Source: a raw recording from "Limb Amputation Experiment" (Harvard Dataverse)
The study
The authors implant a dorsal thoracic window in adult flies so that the same ventral nerve cord can be imaged repeatedly. In this experiment ten females were imaged about daily from day 1 to day 15: five intact controls and five with the left front leg amputated at about day 2.

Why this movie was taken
It is one of the five controls, with no leg removed, kept for comparison with the amputated flies. Genotype Act88F-Rpr/+; iav-Gal4/UAS-GFP. White is GFP in axons of chordotonal (proprioceptive) sensory neurons in the front-leg (T1) region; it shows structure, not activity. The fly was under CO2 for two-photon imaging. There are 15 frames; frame N is day N after implantation, spanning 13.9 days. Each is a standard-deviation projection of a lightly smoothed z-stack (101 planes, 1 µm apart), so depth is lost. Frames are rotated and shifted into alignment; black margins lie outside that day's field. Contrast is fixed (gamma 0.65), with no bleach correction. Photobleaching, daily remounting, tilt, depth coverage and optical clarity can alter brightness and apparent shape, even on one side. Inferred orientation: anterior up, fly's left on image left; 0.472 µm/pixel (272 x 181 µm).

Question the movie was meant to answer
In a fly with all legs intact, how do the labelled axons on the two sides compare from day to day over two weeks, if they change at all?

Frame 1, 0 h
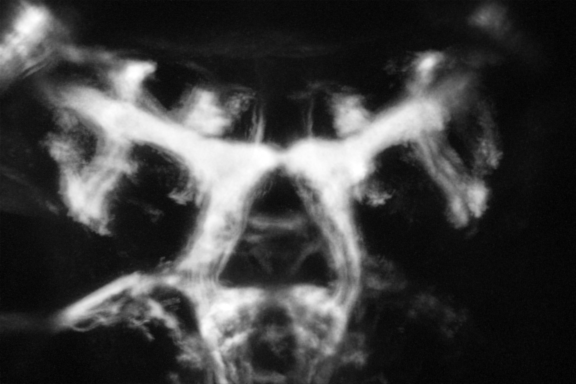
The GFP-labelled axons belong to chordotonal neurons, stretch-sensitive proprioceptors whose cell bodies sit out in the legs and other appendages. In the front leg, most come from the femoral chordotonal organ. Other work shows that its claw, hook and club neurons report tibia position, movement direction and vibration to separate circuits: claw and hook axons feed local leg motor circuits, whereas club axons mainly feed intersegmental and ascending ones (PMC12048489). Act88F-Rpr kills the flight muscles, probably to clear the optical path through the thoracic window.

On day 1 this projection looks intact on both sides. Each front-leg trunk runs inward as a continuous, densely filled bundle, gives off lateral and anterior tufts, and nearly meets its partner at the midline, where club-type axons would be expected. Longitudinal bundles continue back toward the middle-leg segment, and fine fibres run forward, probably ascending toward the brain, as a few front-leg club axons do (PMC12048489).

The sides already differ: the left posterolateral arbor is about twice as bright, and a more posterior nerve enters clearly only on the left. Tilt or depth coverage could explain this, so it is a baseline, not evidence of loss.

Amputation would cut axons from their cell bodies and should trigger Wallerian degeneration. With every leg kept, this fly tests how stable attached axons appear over two weeks of repeated imaging.

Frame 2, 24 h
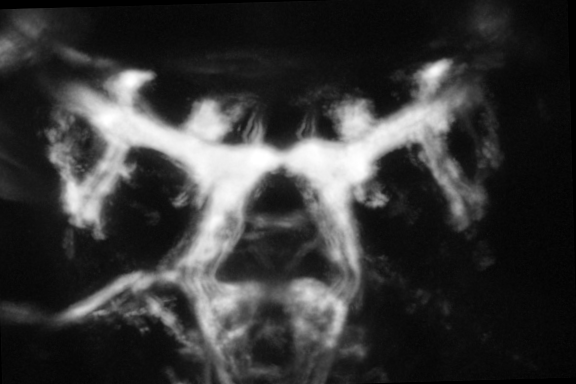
The chordotonal axons keep the same layout over this first day. Both front-leg trunks remain continuous, still meet near the midline, and carry the same tufts and posterior bundles. The neurons are presumably still supplying their terminals by axonal transport from cell bodies in the intact legs.

The right posterolateral arbor dims more than any other front-leg part on its side, by about a fifth overall and more at its tip, while its left counterpart keeps its brightness; both look slightly more granular and still reach about as far. The grains are probably terminal varicosities rather than fragments, since the branches feeding them are unbroken. On the left the lateral tuft and middle-leg territory dim instead, and the fine anterior fibres separate more clearly into strands on both sides, while tissue at the far left edge fades. A change in depth or tilt after remounting explains this mixed pattern better than growth or loss.

The more posterior nerve still enters clearly only on the left; its outer stretch brightens as its inner stretch dims, again as expected if the view tilted. That asymmetry has lasted two sessions, but the fly's anatomy and a consistently tilted or partial view remain equally possible causes.

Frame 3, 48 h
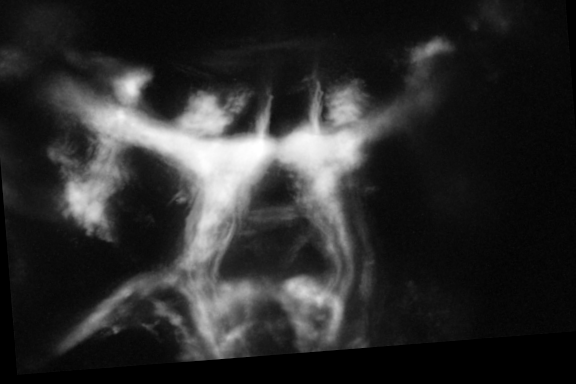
The right front-leg axons seem to have lost their lateral part, but more likely they are still there and poorly imaged. The right trunk fades smoothly away from the midline, to about a tenth of its day-1 signal in its outer stretch, and the posterolateral arbor drops within a day to a diffuse glow of about 3%. That glow still sits where the arbor was, with a hazy limb joining it to the trunk. The right lateral tuft dims but keeps a crisp outline. The left arbor persists, blurrier.

Axotomy would not readily do this. In two flies of this dataset whose left front leg was amputated, the severed arbor still kept about a third to a half of its signal two days after the cut and turned grainy; here almost all the arbor's signal goes in one day and what remains is smooth. The right medial terminals stay bright and continuous, and the fading trunk blurs without breaking into beads. Meanwhile the fine anterior fibres can be followed farther on both sides, and faint strands appear beside the right posterior bundle, as expected if tilt or depth shifted. Tissue or clouding over the right side could add to this. Early degeneration of some axons can't be excluded from one session.

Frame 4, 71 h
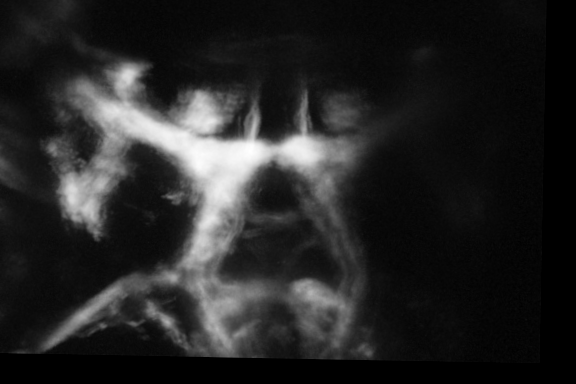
The right front-leg axons lose more of their signal, most strongly away from the midline, while the left trunk, tufts and posterolateral arbor hold steady. The right trunk is down to about 3-5% of its day-1 signal and the lateral tuft to under 4%, the anterior tuft is a dim haze, and the bright medial terminals have shrunk toward the midline.

Poor optical access over the right side still explains this best. The loss is graded and cuts across different targets: the longitudinal bundle and, more mildly, the middle-leg territory also dim. The bundle stays continuous and the right anterior fibres remain sharp, without beads or fragments. The right posterolateral arbor barely changes from the day before: its faint glow now shows a tip, a limb leading back toward the trunk and a trace of its outer limb, as a veiled but intact arbor would.

Degeneration isn't excluded. The right medial terminals are no longer uniformly spared, and in other work gustatory axons in this neuropil are gone two days after the front leg is cut (PMC5565368). The surviving midline signal might also include axons from the left, if some cross. Accidental nerve damage therefore remains possible even with the leg attached; stronger signal from the trunk and arbor in a later session would argue against it.

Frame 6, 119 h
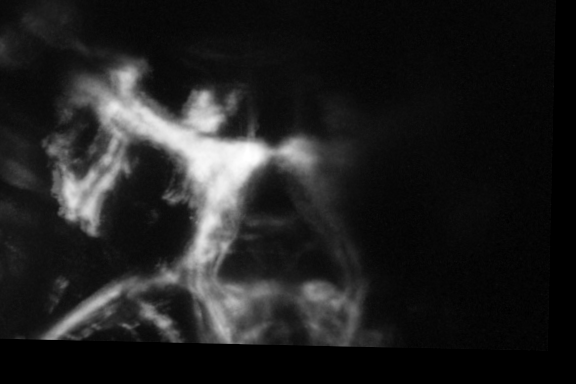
The right front-leg axons go on dimming from the outside inward, then dim everywhere. By 95 h the trunk, the anterior tuft and the lateral part of the medial terminals lose roughly 40-50% of their remaining signal, while the longitudinal bundle holds steady and even resolves into continuous strands. By 119 h the bundle too is a faint blur at less than half that signal, the medial terminals have shrunk to a dim knob by the midline, and the anterior tuft is almost gone.

The fine anterior fibres argue for a worsening view: they fade on both sides between the last two sessions, leaving only a short stub on the left, although the left front-leg trunk feeding that region is unchanged. Damage confined to the right nerve would not readily explain that. An opaque patch spreading over the right and anterior midline, or a new tilt, probably would. Meanwhile the left posterolateral arbor sharpens into separate strands, so its axons look intact.

Unbroken strands at 95 h also weaken the case for widespread degeneration there, but the bundle may carry axons from other legs. The right trunk and posterolateral arbor persist only as faint glows in their old places, dimming along with everything else on that side. Loss of some front-leg axons remains possible.

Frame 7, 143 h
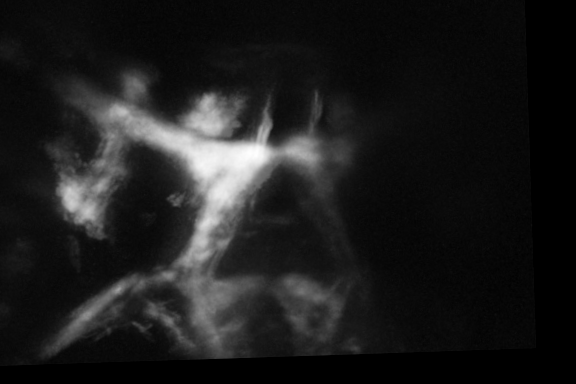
The fine anterior axons come back into view on both sides, so their loss at 119 h was a failure to image them. The left ones rise from the midline as a pair of unbroken strands and the right one as a thinner strand. Adult axons are not expected to regrow this far, on both sides at once, in a day. This supports the earlier reading of a changed view, at least for these fibres.

The left axons now lose signal laterally: the outer trunk drops by about a third, the lateral tuft by more than two thirds, and the posterolateral arbor blurs from strands into grainy clumps, while the left medial terminals keep their brightness. A small terminal cluster beside the left bundle looks detached, probably because its feeding branches dropped out of view. A shift in depth or tilt fits this mix, and shows that even intact axons can lose most of their lateral signal in a day.

On the right, the trunk and posterolateral arbor remain only as very faint glows, little changed from 119 h, and the longitudinal bundle and middle-leg terminals are somewhat dimmer. Some right-side axons clearly persist, but they may not come from the front leg, so partial loss there remains possible.

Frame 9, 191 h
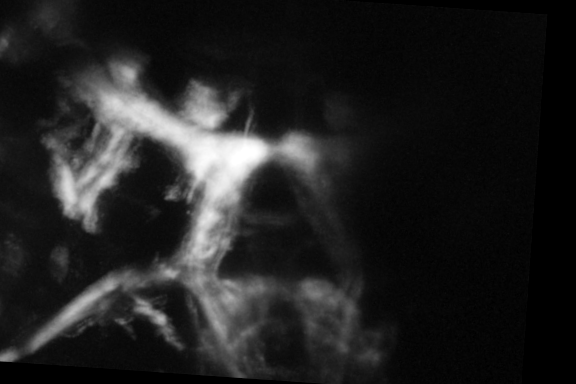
The left front-leg axons regain their fine structure, so the lateral dimming and clumping at 143 h were probably a poor view rather than loss. The posterolateral arbor resolves again into long parallel strands by 167 h and keeps them at 191 h, and the outer trunk brightens by about half. The terminal cluster beside the left bundle now lies next to fine branches leaving that bundle, supporting the idea that its feeding branches had been out of view.

The right front-leg axons are now at their faintest. The trunk and lateral tuft give about 1% of their day-1 signal, the anterior tuft is only a haze, and the posterolateral arbor is a trace that scarcely stands out from background. The longitudinal bundle resolves into continuous strands at 167 h, then blurs but still links the midline terminals to the middle-leg territory, where more terminals come into view. These axons have persisted, although some may belong to other legs. Because the left side can sharpen while the right stays dim, the cause lies on the right, either in the path above those axons or in the axons themselves, and front-leg loss remains unresolved.

The anterior fibres, visible on both sides at 167 h, shrink to one thin left strand at 191 h. They have vanished and returned before, so this is probably another change of view.

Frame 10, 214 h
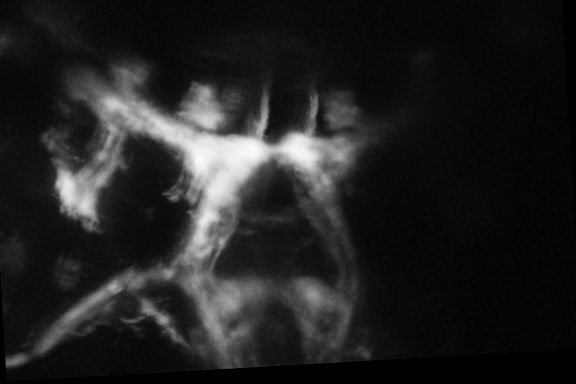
The right front-leg axons reappear over much of their inner territory, so most of the earlier dimming there was probably a poor view rather than degeneration. In one day the anterior tuft and the lateral part of the medial terminals brighten four- to fivefold and the inner trunk about threefold, and the longitudinal bundle resolves into continuous strands. A very faint band now leads outward along the path of the trunk, toward a dim patch where the lateral tuft lay. Regrowth of all this in a day is implausible for adult axons. The relative brightness of the parts is telling too: medial terminals, tufts and trunk each return close to the level they had at 71 h, as if the same view had been restored.

The anterior fibres also return on both sides, while the left outer trunk dims slightly and its posterolateral arbor loses some strand detail. Such a mixed pattern again points to altered tilt, depth or clarity.

The outermost axons lag. The right posterolateral arbor gives only a trace of glow in its old place and the inner trunk is still at about 4% of its day-1 signal, so loss of some axons can't be excluded.

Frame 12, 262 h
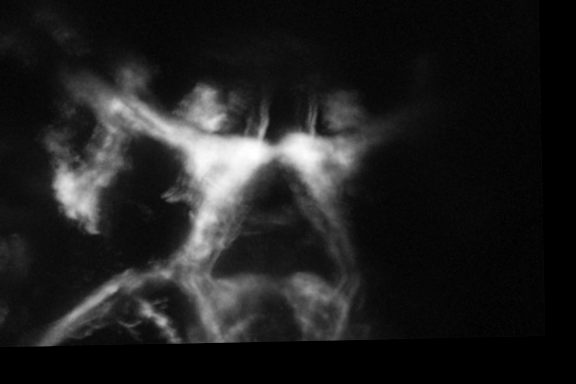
The right front-leg axons hold their recovered territory for two more days. The medial terminals stay bright and spread laterally, the anterior tuft persists, and the faint band along the trunk's path becomes slightly clearer. About nine days have passed since the outer part of this side first dimmed sharply. In other work front-leg gustatory axons disappear from this neuropil within two days of the leg being cut (PMC5565368), so a signal that is steady or rising this late fits axons still connected to the leg.

The medial terminals alone are weak proof. In two flies of this dataset with an amputated front leg, some medial signal remains on the severed side even after two weeks, perhaps from chordotonal axons that enter by other nerves or cross from the other side. What those severed sides show, however, is lasting decline to a low level, not a return from near zero.

The right longitudinal bundle blurs at 238 h, then resolves into strands entering the middle-leg territory. The anterior fibres separate into several strands on both sides at 262 h, and the left trunk shows a lengthwise split, while the left posterolateral arbor turns grainier without shrinking. Sharpening in some places and blurring in others fits a small change in focus or tilt better than remodelling.

The right posterolateral arbor remains a bare trace, so selective loss of some of those axons is still possible.

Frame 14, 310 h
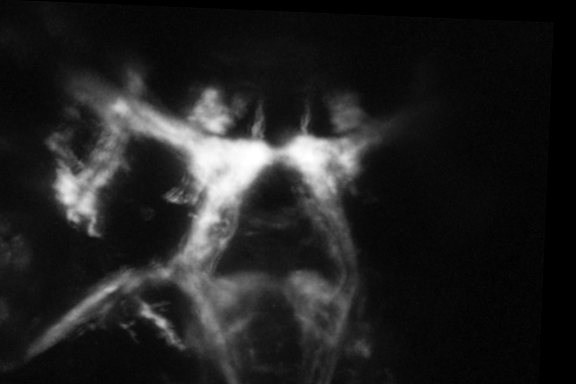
The labelled axons keep their layout for two more days, and the inner right front-leg territory stays recovered: the medial terminals are bright, with clearer clumps along their lateral edge by 310 h, the anterior tuft persists, and the faint trunk band still leads outward and is slowly brightening. Five sessions of this strengthen the case that many right axons are still supplied by living cell bodies in the leg.

The field now reaches farther back, showing both longitudinal bundles running unbroken through the middle-leg territory, with a small terminal cluster lateral to the right one. This is wider coverage, not growth. No right counterpart to the left posterior nerve appears, so that asymmetry has persisted since day 1.

The left posterolateral arbor turns crisper without spreading, while the anterior fibres thin to single strands, then short wavy stubs, on both sides. Such opposite changes again suggest altered focus or tilt. The right posterolateral arbor shows a little more of its faint glow by 310 h, in the same place and rising with the trunk, which leans toward hidden rather than lost axons, although some loss can't be ruled out.

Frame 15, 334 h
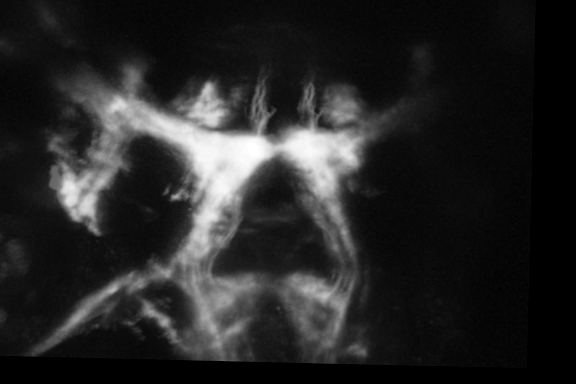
The chordotonal axons end the two weeks with their main layout preserved, and the right front-leg axons gain more support for survival. Both sides brighten in this session, the left trunk by about a third, but the right tufts gain more: the anterior tuft doubles and the dim patch at the far end of the trunk's band, mirroring the left lateral tuft, brightens more than threefold. This fits axons still running in from an attached leg and seen through a slightly clearer view. The right longitudinal bundle also resolves into several unbroken strands where it enters the middle-leg territory, faint strands reappear beside it as at 48 h, and dim terminals return lateral to that territory.

The anterior fibres turn from stubs into multi-stranded, branching bundles on both sides within a day, while the small cluster beside the left bundle breaks into a few clumps and the left posterolateral arbor softens. As before, a shift in focus or tilt explains this better than simultaneous growth and loss.

The right posterolateral arbor, last clearly seen at 24 h, ends as a blurred glow of about 1% of its day-1 signal, roughly three times its lowest level and still in place. Most of it is probably hidden, though partial loss can't be excluded, so this control shows that one-sided dimming alone cannot establish degeneration.

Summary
Chordotonal neurons sense limb stretch, position and vibration. Their cell bodies sit in the periphery, so their central axons depend on an intact nerve. On day 1 both front-leg trunks fed midline terminals, lateral and anterior tufts, posterolateral arbors and longitudinal bundles. The left layout persisted to 334 h, with changes in sharpness, reversible swings in brightness and some overall dimming. On the right, signal faded from the outside inward: between 24 and 48 h the posterolateral arbor fell to about 3% of its day-1 signal and the outer trunk to a tenth, and the medial terminals shrank through 71 h to a dim knob by 119 h. The outer parts were faintest at 167-191 h. At 214 h the medial terminals, tufts and stranded longitudinal bundle returned within a day, each close to its 71 h level, and stayed or brightened through 334 h. That is too fast for adult regrowth, so most of this dimming was probably poor optical access. The right posterolateral arbor was last clear at 24 h, but a blurred glow kept its place, almost vanished at 167-191 h, and rose about threefold by 334 h, along with the trunk. Fine anterior fibres vanished and returned several times, often on both sides together, again suggesting a changing view.

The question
The movie answers it partly. The sides were similar but not equal at 0 h, then differed strongly: the left axons kept their layout throughout, while the right dimmed from 48 h, was faintest at 167-191 h, and had partly recovered from 214 h to 334 h. The return of the inner right territory and the residual arbor glow argue against wholesale degeneration. In two amputated flies of this dataset, the severed arbor faded over several days, turned grainy and never came back. No frame shows convincing new growth. Partial loss of right posterolateral axons can't be excluded, and gradual bleaching can't be separated out. The comparison is therefore good for layout but poor for left-right brightness. In two other controls the right posterolateral arbor was also much dimmer than the left and dimmed further, so lateral dimming is not peculiar to this fly.

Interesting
1. The right-sided shading may itself be biological. It spread inward by 119 h and had partly lifted by 214 h, so a wound response, displaced fat body or trachea could have scattered light. Low confidence; tilt would also work, and right-sided dimming in other controls may point to the shared preparation or viewing angle. Brightfield images and a second, uniformly expressed neural marker would test it.

2. A more posterior nerve enters clearly only on the left in every session. It could be the wing nerve, through which wing chordotonal axons enter (PMC12975126 reports that iav-Gal4 labels those of the wing radius), or a middle-leg nerve. In other flies of the dataset it shows mainly on the left in some, mainly on the right in one control and on neither side in another, so a partly captured, probably paired nerve is more likely than damage. I am confident of the asymmetry, not its cause. Post-mortem confocal imaging would test it.

3. Faint transverse bands lie between the longitudinal bundles at 0 h and recur through 334 h, and similar bands appear in other flies. They could be axons crossing the midline, which would help supply the dimmed side, or background tissue. Low confidence; single-neuron labelling, or cutting one nerve and checking the opposite terminals, would decide.

